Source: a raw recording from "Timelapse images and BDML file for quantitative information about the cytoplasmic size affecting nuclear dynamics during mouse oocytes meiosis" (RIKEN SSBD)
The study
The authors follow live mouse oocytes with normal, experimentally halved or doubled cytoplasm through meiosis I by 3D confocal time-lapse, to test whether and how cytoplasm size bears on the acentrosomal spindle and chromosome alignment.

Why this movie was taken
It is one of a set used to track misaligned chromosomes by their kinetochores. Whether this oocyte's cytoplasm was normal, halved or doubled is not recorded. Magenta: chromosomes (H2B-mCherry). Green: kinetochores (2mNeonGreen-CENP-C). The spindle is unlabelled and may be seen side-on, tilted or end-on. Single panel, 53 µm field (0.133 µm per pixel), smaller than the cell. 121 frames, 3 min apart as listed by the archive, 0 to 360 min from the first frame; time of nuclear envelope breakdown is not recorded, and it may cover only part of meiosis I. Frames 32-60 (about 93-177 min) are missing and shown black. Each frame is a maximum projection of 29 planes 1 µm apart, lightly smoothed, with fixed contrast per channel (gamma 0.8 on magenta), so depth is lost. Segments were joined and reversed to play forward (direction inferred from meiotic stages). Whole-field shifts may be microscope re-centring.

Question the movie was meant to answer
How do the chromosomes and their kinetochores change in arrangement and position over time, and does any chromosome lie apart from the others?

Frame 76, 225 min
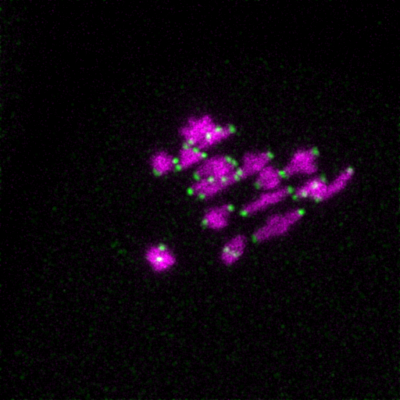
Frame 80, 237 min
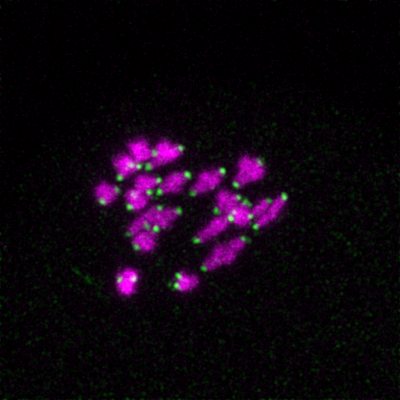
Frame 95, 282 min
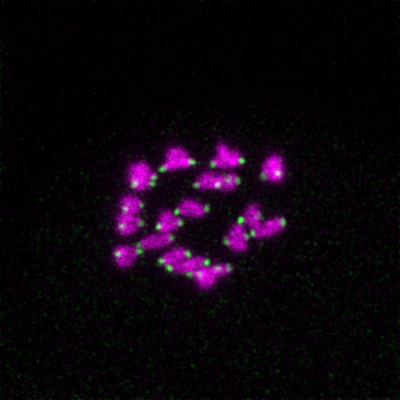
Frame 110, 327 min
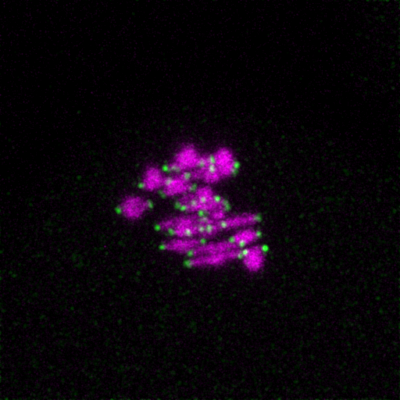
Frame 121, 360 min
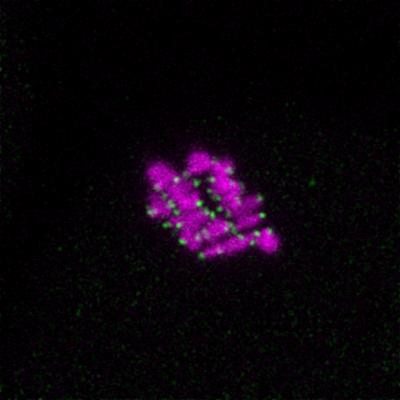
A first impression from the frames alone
A misaligned bivalent appears to pass the equator and emerge on the opposite flank before aligning. Frames: the lone body reaches the group at 243-252 min, is partly hidden at 255-264 min, and a similarly compact, strong-H2B body emerges on the far flank from 267 min. It stands clear at 282 min and rejoins by 327 min. Its CENP-C spots stay about 2 µm apart until after the crossing, then widen to about 3 µm before it rejoins. Known: congression is usually pictured as movement toward the equator followed by capture there. Inference: an attachment facing one pole may have been exchanged for one facing the other, or the body may have slid along the spindle surface, so the equator alone did not secure biorientation. A rolling spindle or an identity swap during overlap could mimic this.

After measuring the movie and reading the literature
A stray chromosome pair crosses the spindle midline
In one live mouse egg cell, a chromosome pair that had strayed to one side of the group appears to have moved past the group's middle, come out on the other side, and only then moved back toward the others.

What could not be tested comes first. Depth is lost in the projection, the spindle is unlabelled, and the event was seen once: one body in one oocyte, and in none of three other movies by eye. An automatic tracker failed on the known case and gives no valid negative.

During meiosis I a paired chromosome (bivalent) must attach to both spindle poles and settle at the equator. In this oocyte one compact, bright bivalent lay well outside the group from 180 min. On the axis of the stretched bivalents, relative to the other chromatin, it starts 16-19 µm to one side, passes zero near 261-264 min, reaches 13 µm on the other side at 285 min, and is back to about 6 µm at 324 min. The sign changes for every axis from 0 to 50 degrees and for two definitions of the centre. The group turned meanwhile, but six of six neighbours shifted by no more than 2.6 µm along the axis, against 15.1 µm for the lone body.

The weak point is identity. In frame 89 the body merges with a neighbouring mass, close to the moment of crossing. Step lengths alone do not settle it: a swap needs 6.2 µm in total, the same identity 7.1. Under a swap, the lone bivalent would simply have stopped at the middle. Brightness argues otherwise: the lone body's peak is 241-245 before, the neighbour's 211-221, and the emerging body's 243-245 in its first three frames. Against this, it dims to 217 by frame 96, and its integrated H2B is 10% lower afterwards with total H2B flat. Overlap in a maximum projection could brighten it briefly. I put a real crossing at about 80%.

CENP-C spots are 1.4-2.2 µm apart on approach and 2.9 µm only during the return, which fits late biorientation. Neither attachment exchange nor sliding along the spindle surface is shown. The other bivalents spread over about 18 µm, so the 'equator' is loose.

The record holds no paper text. The likely source, cited in PMC12457643, could not be opened, and its Figure 5D may plot this track. The nearest paper opened, PMC2615114, shows unpaired fly chromosomes crossing the midzone, with loss and regain of attachment proposed. Fly spermatocyte kinetochores also jump between poles. What is left as new is a single mouse example of overshoot and return: a new case of a known kind, with its cause untested.

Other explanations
1. Identity swap with the neighbouring triangular mass at frame 89 (about 15%): the lone body would then have stopped near the middle, as in ordinary congression. For: summed steps 6.2 µm for swap against 7.1; 10% lower H2B and later dimming. Against: emerging peak 243-245 matches the lone body (241-245), not the mass (211-221), and dimmer bodies remain behind it in frames 90-91.
2. Rolling or tilting of the spindle (about 5%). For: neighbours move up to 7 µm across the axis. Against: 6 of 6 neighbours shift by 2.6 µm or less along it, lone 15.1. Tilt in depth cannot be measured.
3. Stage drift (<1%): values are relative to the group.
4. As mechanism, surface sliding without exchange of pole attachment (about 50%) cannot be told from attachment exchange.
5. Oscillation of an already bioriented body: unlikely, since CENP-C separation is 1.4-2.2 µm on approach and the travel is about 30 µm.

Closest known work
PMC2615114 (passages read), nearest: in live Drosophila oocytes an achiasmate X crawls along the autosomes, crosses the spindle midzone and may cross repeatedly; loss and regain of pole attachment is proposed. Same: meiosis I oocyte, acentrosomal spindle, midzone crossing beside aligned chromosomes. Differs: unpaired chromosomes, fly, no matching two-spot kinetochore track. Left as new: one mouse body with two CENP-C spots, taken as a bivalent, overshooting and returning.
PMC5957430 (passages read): Drosophila spermatocyte kinetochores jump toward one pole and later the other, scored as re-orientation; it says bivalents re-orient rarely there compared with mouse oocytes. Differs: cell type, kinetochores scored rather than a whole bivalent crossing.
PMC12457643 (passages read): mouse oocyte chromosomes congress along the spindle surface to the equator's rim, then are stretched and aligned; no overshoot in the passages read.
PMC9101661 and PMC3220673 (opened, searched words had no match).
Kitajima et al. 2011 (Cell), kinetochore tracking in mouse oocytes: seen only as a citation, not read.

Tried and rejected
Automatic nearest-peak tracking with several intensity weights lost the body after about frame 89, so it was dropped as evidence and as a negative test elsewhere. CENP-C separation in frames 85-93 was rejected because neighbours' spots enter the window. H2B comparison with other isolated bodies had only 5 measurements per window, so peak brightness of the specific neighbour was measured instead. Single-frame axes were noisy (-72 degrees in frame 84), so a 9-frame mean was used and fixed axes checked. Motion-only identity was tested and does not favour the claim. My earlier statement that the body is brightest from frame 77 was wrong: it holds for frames 79-92. Cytoplasm size, depth and attachment cannot be tested.

